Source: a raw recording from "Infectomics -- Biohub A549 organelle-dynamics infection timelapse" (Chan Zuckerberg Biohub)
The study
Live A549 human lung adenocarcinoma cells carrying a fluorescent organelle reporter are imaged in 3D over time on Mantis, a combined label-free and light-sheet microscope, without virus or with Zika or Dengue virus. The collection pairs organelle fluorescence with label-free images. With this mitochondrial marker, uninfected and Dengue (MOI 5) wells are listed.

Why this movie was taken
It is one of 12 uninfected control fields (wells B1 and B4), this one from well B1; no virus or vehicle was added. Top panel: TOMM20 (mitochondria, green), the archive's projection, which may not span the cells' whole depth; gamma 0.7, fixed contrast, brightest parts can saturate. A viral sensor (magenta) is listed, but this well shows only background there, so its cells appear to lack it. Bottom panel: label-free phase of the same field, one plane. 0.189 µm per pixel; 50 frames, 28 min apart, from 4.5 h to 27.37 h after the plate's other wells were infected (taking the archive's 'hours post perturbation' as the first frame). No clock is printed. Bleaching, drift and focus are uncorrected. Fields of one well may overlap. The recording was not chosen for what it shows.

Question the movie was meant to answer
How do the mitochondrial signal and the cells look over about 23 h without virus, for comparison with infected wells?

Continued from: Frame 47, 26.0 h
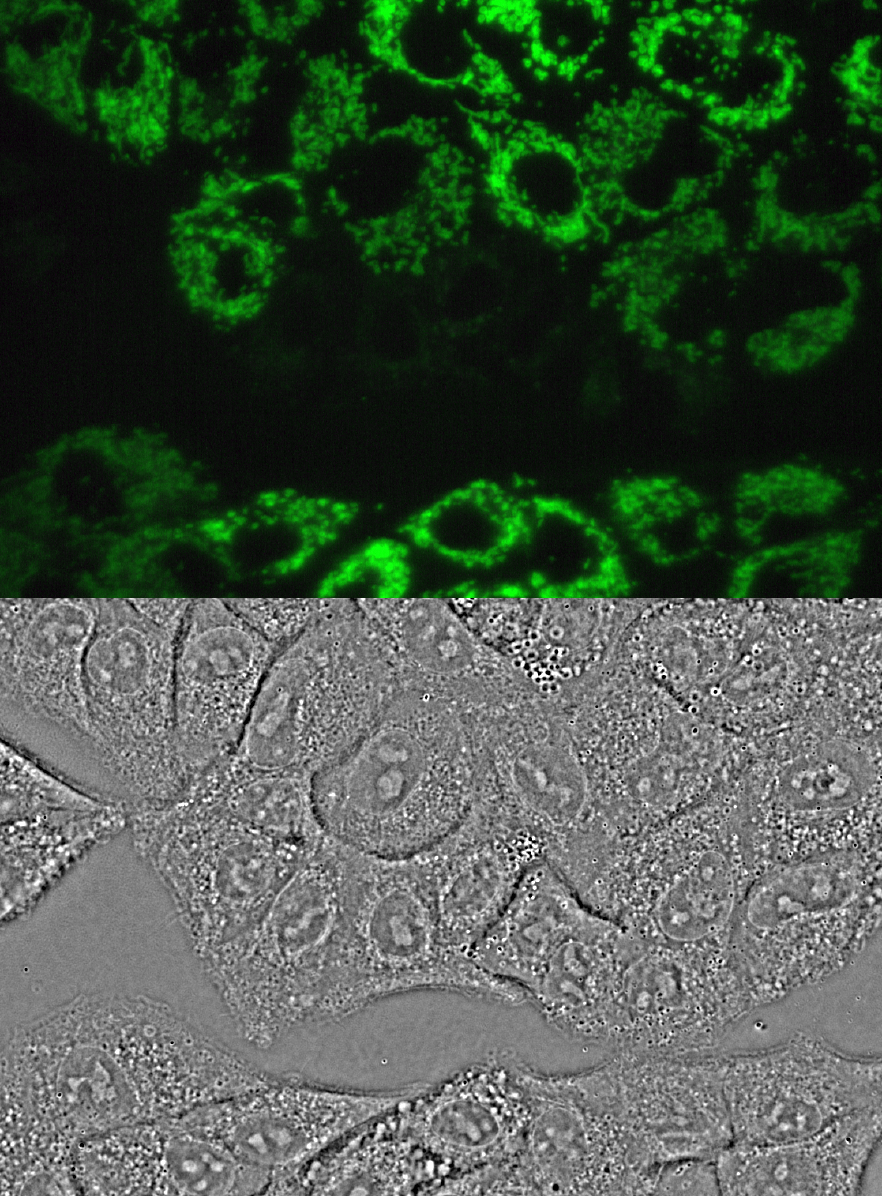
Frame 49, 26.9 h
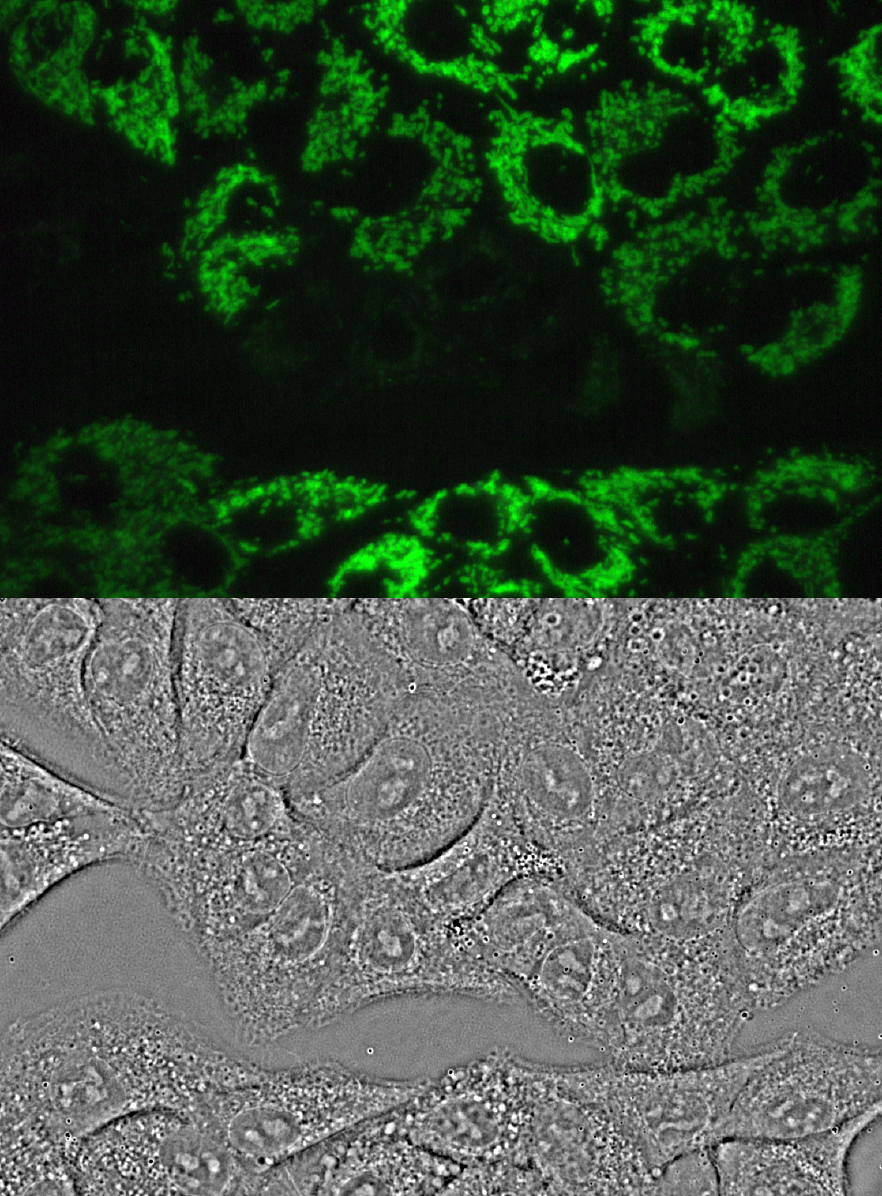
The two free edges are converting first contact into broader contact, with no new rounding or cleavage. The upper island's margin overlaps or abuts the lower island along a longer stretch, and its other tip now also seems to meet the lower cells, almost enclosing the pocket of bare substrate. Spreading lamellae could be starting junctions here, but phase alone cannot show cadherin assembly.

In the small cell near the gap cell, the nucleus shifts about 3–4 µm away from the gap, until it lies against its weakly labelled neighbour. Its mitochondrial ring opens on that side by 26.4 h and becomes a gap-facing cap by 26.9 h, as does its sister-like neighbour's arch. Nuclear displacement with transport along microtubules is likely; separate rods remain, so this is redistribution rather than fragmentation.

The gap cell's attachment broadens and its edge smooths by 26.9 h, again arguing against apoptosis. The contractile lower-island cell keeps its nucleus and perinuclear mitochondria, and its refractile vesicles or blebs subside once more.

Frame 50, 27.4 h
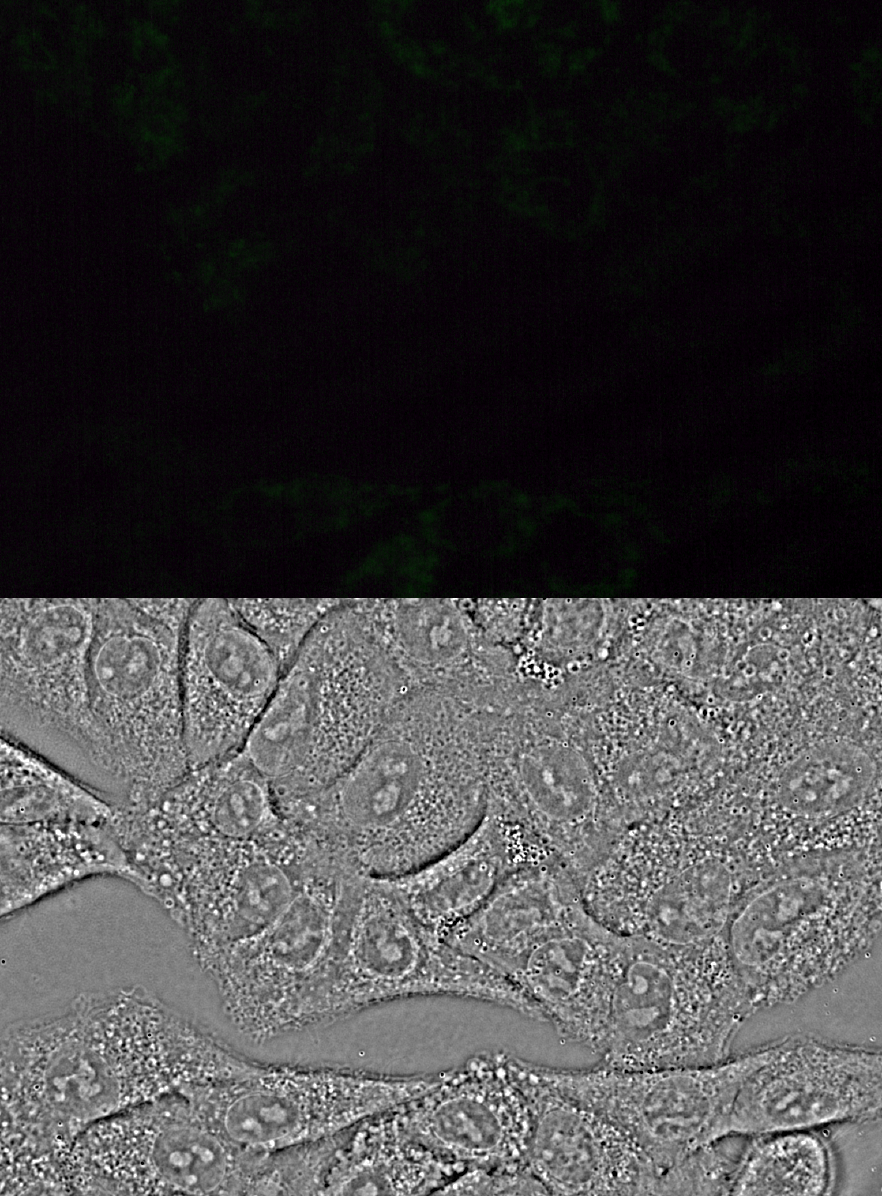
The sheet stays alive and mostly in interphase, so the near-total loss of TOMM20 signal is almost certainly an imaging failure (lost light-sheet focus or illumination) rather than loss of mitochondria. It hits every cell at once within 28 min and leaves a blurred residue over the formerly brightest ones, while phase shows intact nuclei, nucleoli and cytoplasm. Mitochondrial shape cannot be judged here, and this timepoint should not be compared with Dengue wells.

The islands keep their contact and the pocket of bare substrate stays open. At the lower border, a previously flat cell has rounded into a thick, sharply edged body, exposing substrate beside it; mitotic entry is plausible, but contraction would look similar. An upper-island cell also draws in its sides yet keeps its nucleus. The contractile lower-island cell is again ringed by refractile vesicles or blebs, and the gap cell remains attached. Divisions, transient rounding and blebbing are therefore all part of this virus-free baseline.

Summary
Without virus, these A549 cells form living, proliferating epithelial islands in which TOMM20-labelled mitochondria are repeatedly repackaged around division and movement. In interphase, rods and threads encircle or cap the nuclei, probably held and moved along microtubules. About a dozen divisions are clear between 6.4 and 24.6 h, and several more are probable where a sister is cut off by the field border. Cells round on retraction fibres, their mitochondria become short and scattered, and within roughly an hour two daughters appear; nuclei, perinuclear clusters and often threads then return. This fits mitotic fission followed by fusion, though neither was measured.

The islands also spread, from covering about 60% of the field to about 90%. A leading cell pushed out ruffled arms, rounded at 14.3 h, became two daughters by 14.8 h, and one daughter resumed the lead. The brightest cell's nucleus moved toward that edge before it divided at 20.8–21.3 h. By 26–27.4 h the islands touched, leaving a pocket of bare substrate. Some cells vacuolated, contracted or blebbed, and mostly recovered.

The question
The movie answers this partly. Up to 26.9 h, TOMM20 shows perinuclear networks with no field-wide collapse or lasting fragmentation; the 4.5, 12.4, 18.5 and 24.1 h frames show this, with rods and threads mixed throughout. Phase shows crowding, frequent mitosis and intact nuclei, with no convincing death, although the gap cell's blebbing kept apoptosis open. Dispersed pieces, rounding, vacuoles and blebs therefore do not by themselves indicate Dengue.

Intensity trends are unreliable because expression varies, background shifts, and bleaching and focus are uncorrected. The 25.0 h frame is soft. The 27.4 h signal loss is technical: it also strikes the other two fields of this well that were examined, and a field of a Dengue well. One field, without infected cells, cannot establish a virus effect.

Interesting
1. The brightest cell's nucleus travelled roughly 45 µm between 12.4 and 19.9 h, about 6 µm per hour and fairly steadily, mitochondria trailing, then the cell divided. Pre-mitotic migration, perhaps drawn by space or tension near the leading daughters, is possible. I am confident of the movement, not the cause; FUCCI reporters with dynein, kinesin or myosin inhibition could test it.

2. One lower-island cell, probably a daughter of a cell that rounded at 16.2 h, repeatedly contracted and shed, or regained, surrounding blebs or vesicles from about 17 to 27.4 h, keeping its nucleus from 17.1 h on and not cleaving again. Unstable cortical tension is likely, early stress possible. Myosin and membrane reporters, ROCK inhibition and a caspase sensor would separate these.

3. Large refractile granules, abundant in many cells at 4.5 h, fall to roughly half as many by 11.5 h although the cells then cover more of the field, and many of those left lie in clusters. Lipid use, secretion or dilution by division could explain this, but a change of phase plane could too, so confidence is low. Lipid-droplet and lamellar-body dyes imaged through the full depth would test it.

